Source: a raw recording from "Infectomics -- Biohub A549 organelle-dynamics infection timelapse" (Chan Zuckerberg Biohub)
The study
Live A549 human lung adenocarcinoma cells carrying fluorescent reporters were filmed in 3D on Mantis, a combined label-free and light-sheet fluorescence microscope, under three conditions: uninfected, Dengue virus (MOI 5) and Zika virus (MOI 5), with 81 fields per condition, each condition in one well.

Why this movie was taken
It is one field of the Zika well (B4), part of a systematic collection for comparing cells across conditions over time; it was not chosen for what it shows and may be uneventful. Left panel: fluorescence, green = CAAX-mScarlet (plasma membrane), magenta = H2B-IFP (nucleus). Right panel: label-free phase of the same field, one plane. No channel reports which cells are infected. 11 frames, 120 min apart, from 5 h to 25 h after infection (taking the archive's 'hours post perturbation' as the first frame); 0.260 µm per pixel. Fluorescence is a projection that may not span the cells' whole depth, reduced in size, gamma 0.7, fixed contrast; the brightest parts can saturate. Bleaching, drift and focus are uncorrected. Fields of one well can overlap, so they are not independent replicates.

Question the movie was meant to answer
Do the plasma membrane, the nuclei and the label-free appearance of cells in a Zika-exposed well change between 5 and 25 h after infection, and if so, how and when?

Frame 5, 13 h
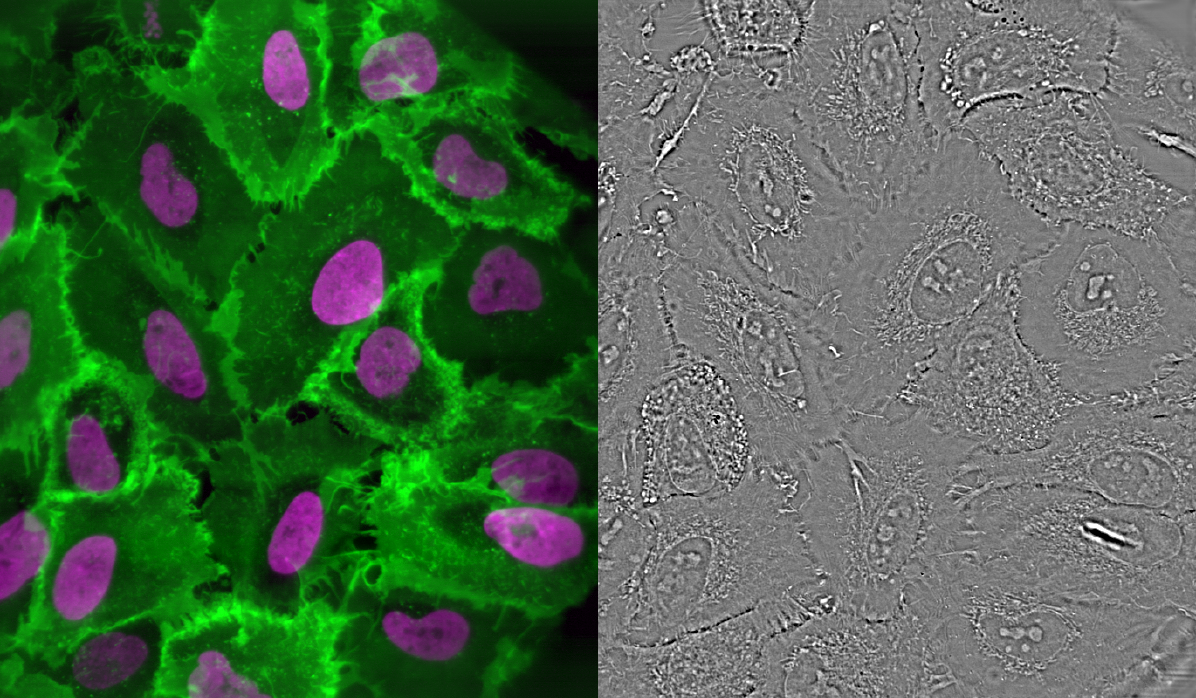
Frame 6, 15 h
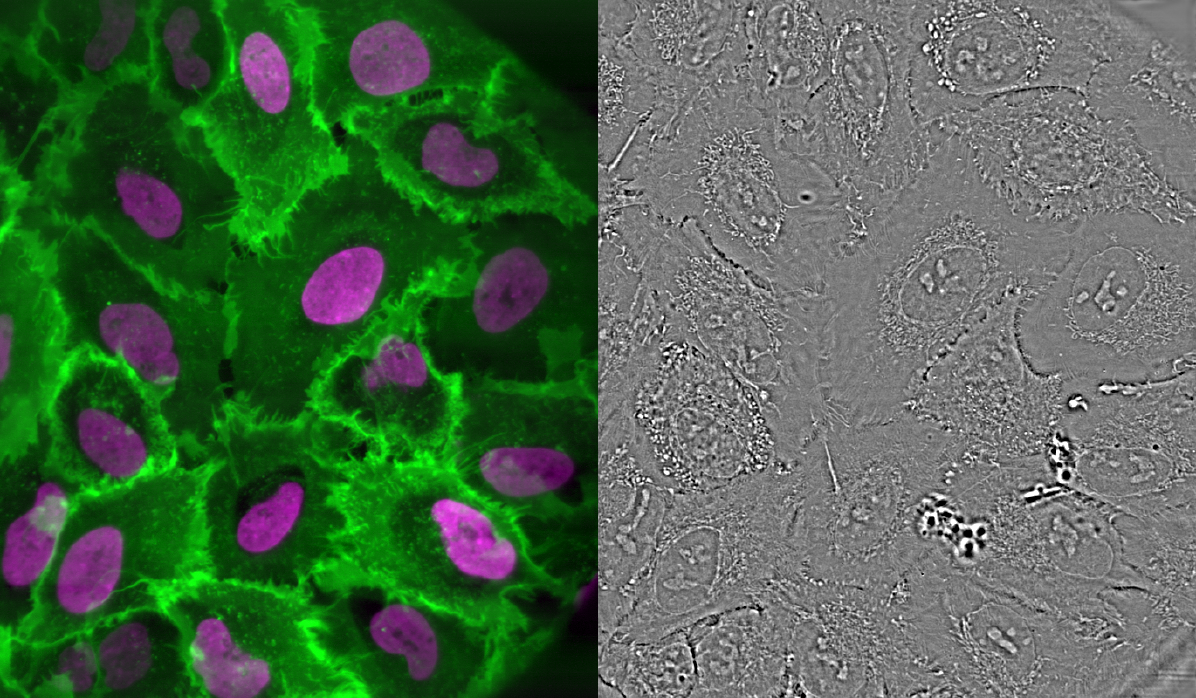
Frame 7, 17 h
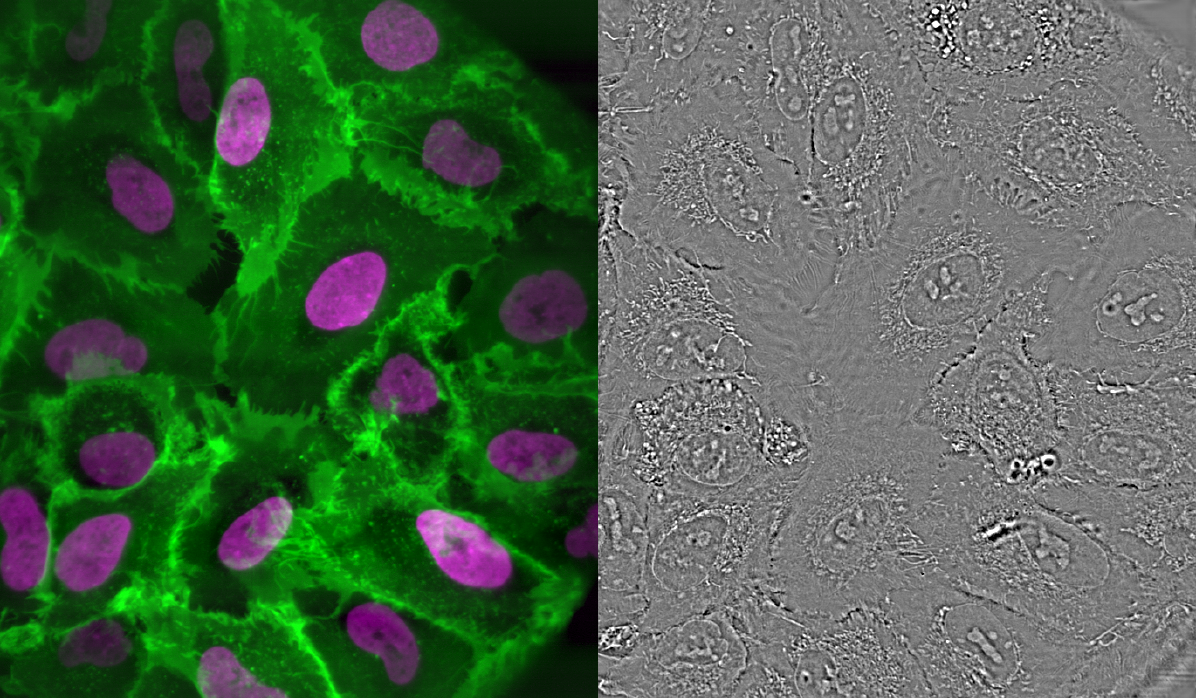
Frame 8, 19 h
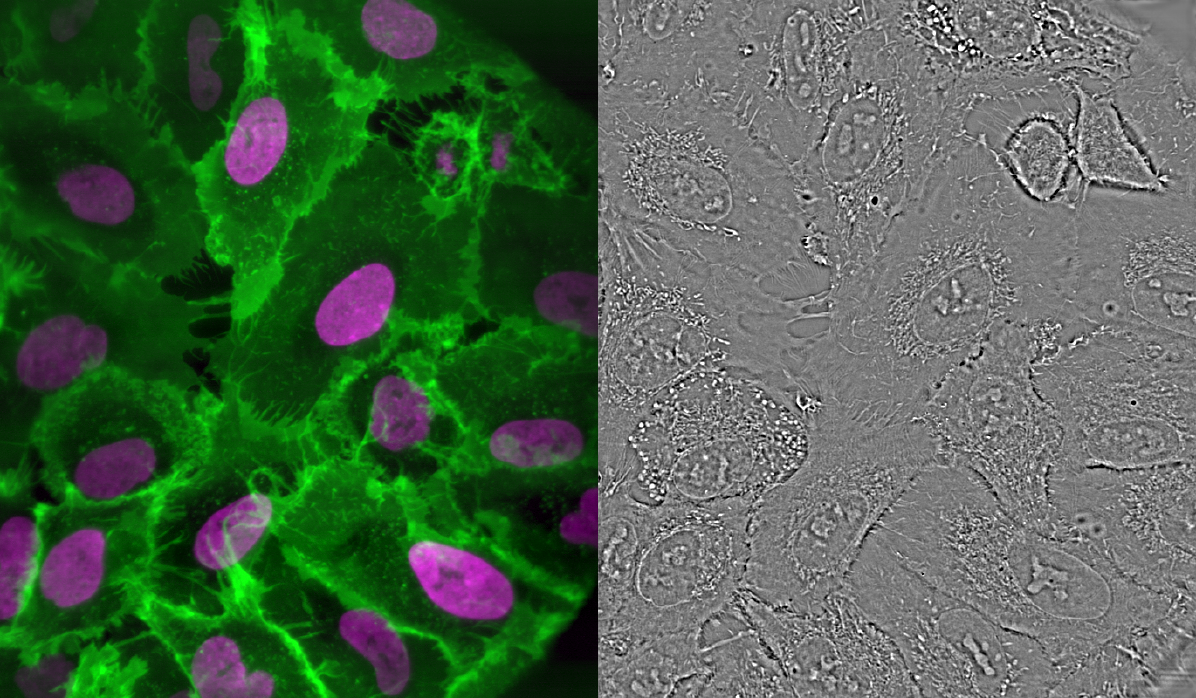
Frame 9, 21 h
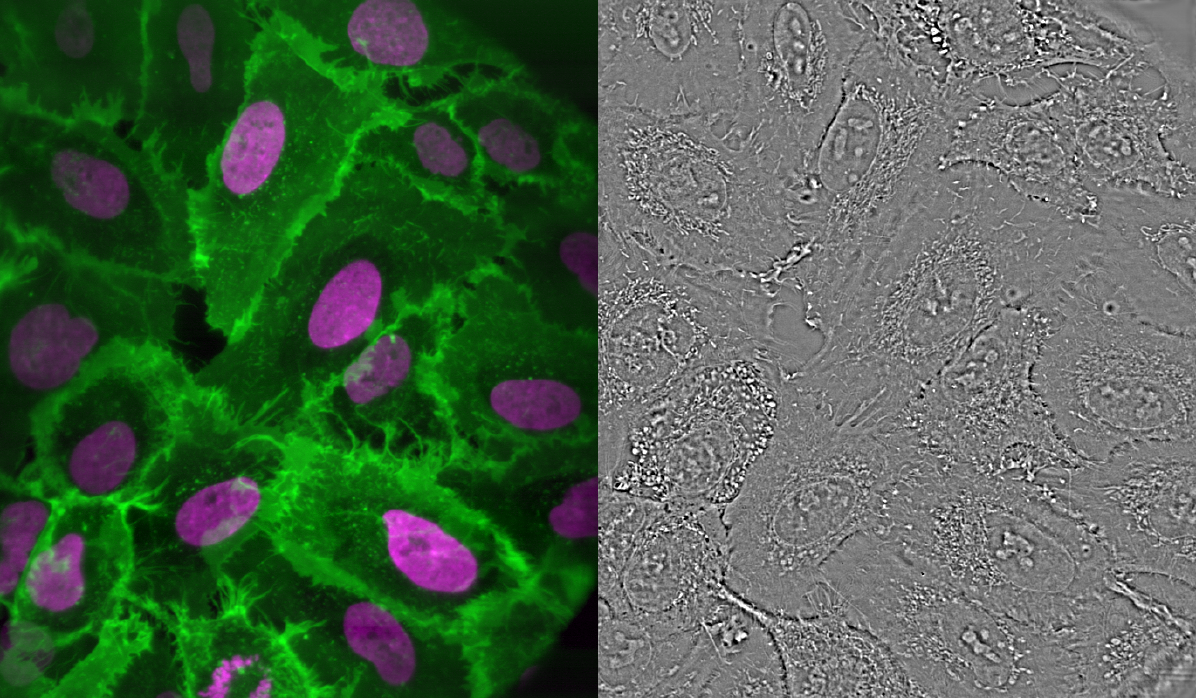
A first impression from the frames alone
CAAX-poor zone beside the nucleus, indenting or displacing it. Three cells show a sharply CAAX-dim area next to the nucleus, with scattered puncta. In the neighbour at 15 h a dark crescent fits the concave side of the nucleus, although that nucleus was a smooth oval at 13 h. In the vesicle-rich cell the nucleus sits eccentrically against a large dim zone from 13 to 21 h. The notes attribute nuclear lobing to cytoskeletal force or pressing membrane, but a bulky compartment without CAAX could also push on the nucleus. In other work, flaviviruses build perinuclear ER-derived replication areas that can distort nuclei, so this is a candidate viral correlate. Ordinary thickness (dorsal membrane outside the projection), a centrosome/Golgi region or a vesicle cluster are equally possible. A dim zone is already suggested around the vesicle-rich cell at early times, and the neighbour later divided.

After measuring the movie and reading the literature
Dim membrane patches near nuclei are not Zika-specific
Some cells in a Zika-exposed well have a patch of weak membrane signal around or beside the nucleus, but about half of the uninfected cells measured show a comparable dim zone, so nothing here ties it to the virus; incomplete capture of tall cells in the projection is the likeliest, but untested, cause.

Two decisive tests could not be run: a z-stack search for membrane above the dim zone, and staining for infection or ER. The cause of the zone is therefore inferred throughout.

What is seen: 3 of 3 named cells have a CAAX-dim area near the nucleus, at roughly a quarter to a half of the surrounding level. It is already there at 5 h in two cells, and field-wide dimness does not change with time.

Pushing is weaker than described. The left nucleus is eccentric but smooth at 13-21 h, without progressive displacement. The neighbour has a shallow dent at 15 h (1.10 um), like those at 5 and 11 h, gone by 17 h; it was in mitosis at 23 h. The central nucleus is lobed in several frames from 5 h, and part of its H2B fades at 15 h, as if outside the projection.

Controls do not support a viral reading. Dim zones occur in 5 of 5 other movies and in 28 of 59 tracked uninfected cells, 21 of 50 Zika cells and 4 of 27 Dengue cells. An uninfected cell shows a close counterpart of the 15 h crescent with puncta. Against this, the main movie has the highest share of dim nuclei (35%), though the second Zika field has the lowest (11%). Per observation, concave nuclei in virus wells faced a much dimmer side more often (41% and 48% vs 20%). Counted by tracked cell, this is 14/33 Zika, 7/11 Dengue and 13/37 uninfected, not significant (p 0.63 for Zika, 0.27 for both viruses), and equally common early and late in Zika.

The likeliest cause, about 65%, is that the projection misses one membrane sheet over tall cell centres. An internal compartment should not erase plasma membrane, and the area beside the nucleus is rarely darker than that over it (22 of 336 sectors). But a simple plateau fails: 173 of 336 sectors are brighter beside the nucleus than over it, 141 are equal, and only 7 of 28 frames are mostly flat. My first plateau measurement (22 of 28 within 20%) used a threshold taken from the nucleus and was partly circular. So the projection could have produced the zone, as the caption and record allow, but this is not shown. Centrosome, Golgi or endosomes in the concavity may add to the dents.

The record has no paper. The viral idea is in print: PMC8699624 describes Zika viroplasms beside concave, bean-like nuclei in SNB19 cells. What remains is an untested CAAX-dim readout in A549, and these movies give no significant evidence for it.

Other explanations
1) Juxtanuclear viral compartment pressing on a nucleus in at least one of the three cells: about 8%. For: published precedent; per observation the concave side is strongly dim in 41% Zika (27 of 66), 48% Dengue (11 of 23) and 20% uninfected (16 of 79) of concave nuclei. Against: by tracked cell the difference is not significant: Zika 14/33, Dengue 7/11, uninfected 13/37 (Zika vs uninfected Fisher p 0.63; both viruses vs uninfected p 0.27). In Zika it is as common at 5-11 h (12/30) as at 13-25 h (15/36). Left nucleus not indented. One well per condition.
2) Centrosome/Golgi/recycling endosomes in the concavity, with CAAX puncta as endosomes: about 45% as a contributor to dents, compatible with the optical account. For: puncta and granular bays by kidney nuclei, also in uninfected and Dengue cells. No marker, untested.
3) Vesicle or lipid-droplet cluster displacing the left nucleus: about 15%. The cell is granular from 5 h; no progressive displacement.
4) Bright overlying neighbour membrane making the rest look dim: contributes for the neighbour cell at 17-19 h.
5) Bleaching or display scaling: cannot produce a local dim zone in one cell.

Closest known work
Nearest: PMC8699624 (opened by passages). Zika in SNB19 cells forms a viroplasm beside the nucleus, mature in 23% of infected cells at 12 h and 79% at 24 h, and the nucleus is 'typically distorted into a concave bean-like shape' next to it (text points to Figure 1a-h and Movie S1); Dengue matures at 48 h. Same: virus, time window, concave nucleus beside a compartment. Differs: ER/viral/dsRNA markers and another cell line; here no marker, zones from 5 h and in uninfected cells. Nothing is left as new for the viral idea except an untested CAAX-dim readout in A549.
PMC13517270 (opened by passages): Zika replication compartment adjacent to the nucleus; NS3 alone builds a similar one; no indentation passage matched.
PMC8435300 (opened by passages): Zika factories and lost Golgi stacks by electron microscopy; no indentation passage matched; cites Cortese et al. 2017, not opened.
PMC10308086 (opened by passages): mechanics of nuclear shape and indentation, no virus.
PMC6971992, PMC7381349 (opened by passages): Zika ER and organelle remodelling; no CAAX-dim zone seen in the passages.
PMC7290758 (abstract only): Golgi-centrosome arrangement over the cell cycle.

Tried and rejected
Uniform plateau over the whole cell centre: came out against (7/28 frames), so the optical probability was lowered from 80% to 65%. Virus-well excess of dim-facing concavities: apparent per observation, not significant per tracked cell; tracking is nearest-neighbour and may split or merge cells. Link between dim ring and nuclear shape: none in Zika (rho 0.02 and -0.04); weak and not significant in uninfected (solidity -0.13, p 0.07; depth 0.13, p 0.06). Concave side dimmer more often than chance in Zika (67% of 66, p 0.009) and Dengue (74% of 23, p 0.03), uninfected 61% of 79, p 0.07; observations repeat cells. Onset during infection: none. Against my reading: the main movie has the highest share of dim nuclei, 35%, vs 14-28% uninfected; the other Zika field has the lowest, 11%. Positive control: the ring measure registers visible cells (neighbour 15 h 0.48, left 17 h 0.54, central 15 h 0.62) but misses some compact ones because the bright rim enters the inner ring (left 9 h 0.97, central 5 h 2.41), so frequencies are uncertain. One script failed. Phase did not independently confirm the neighbour's 15 h H2B concavity.

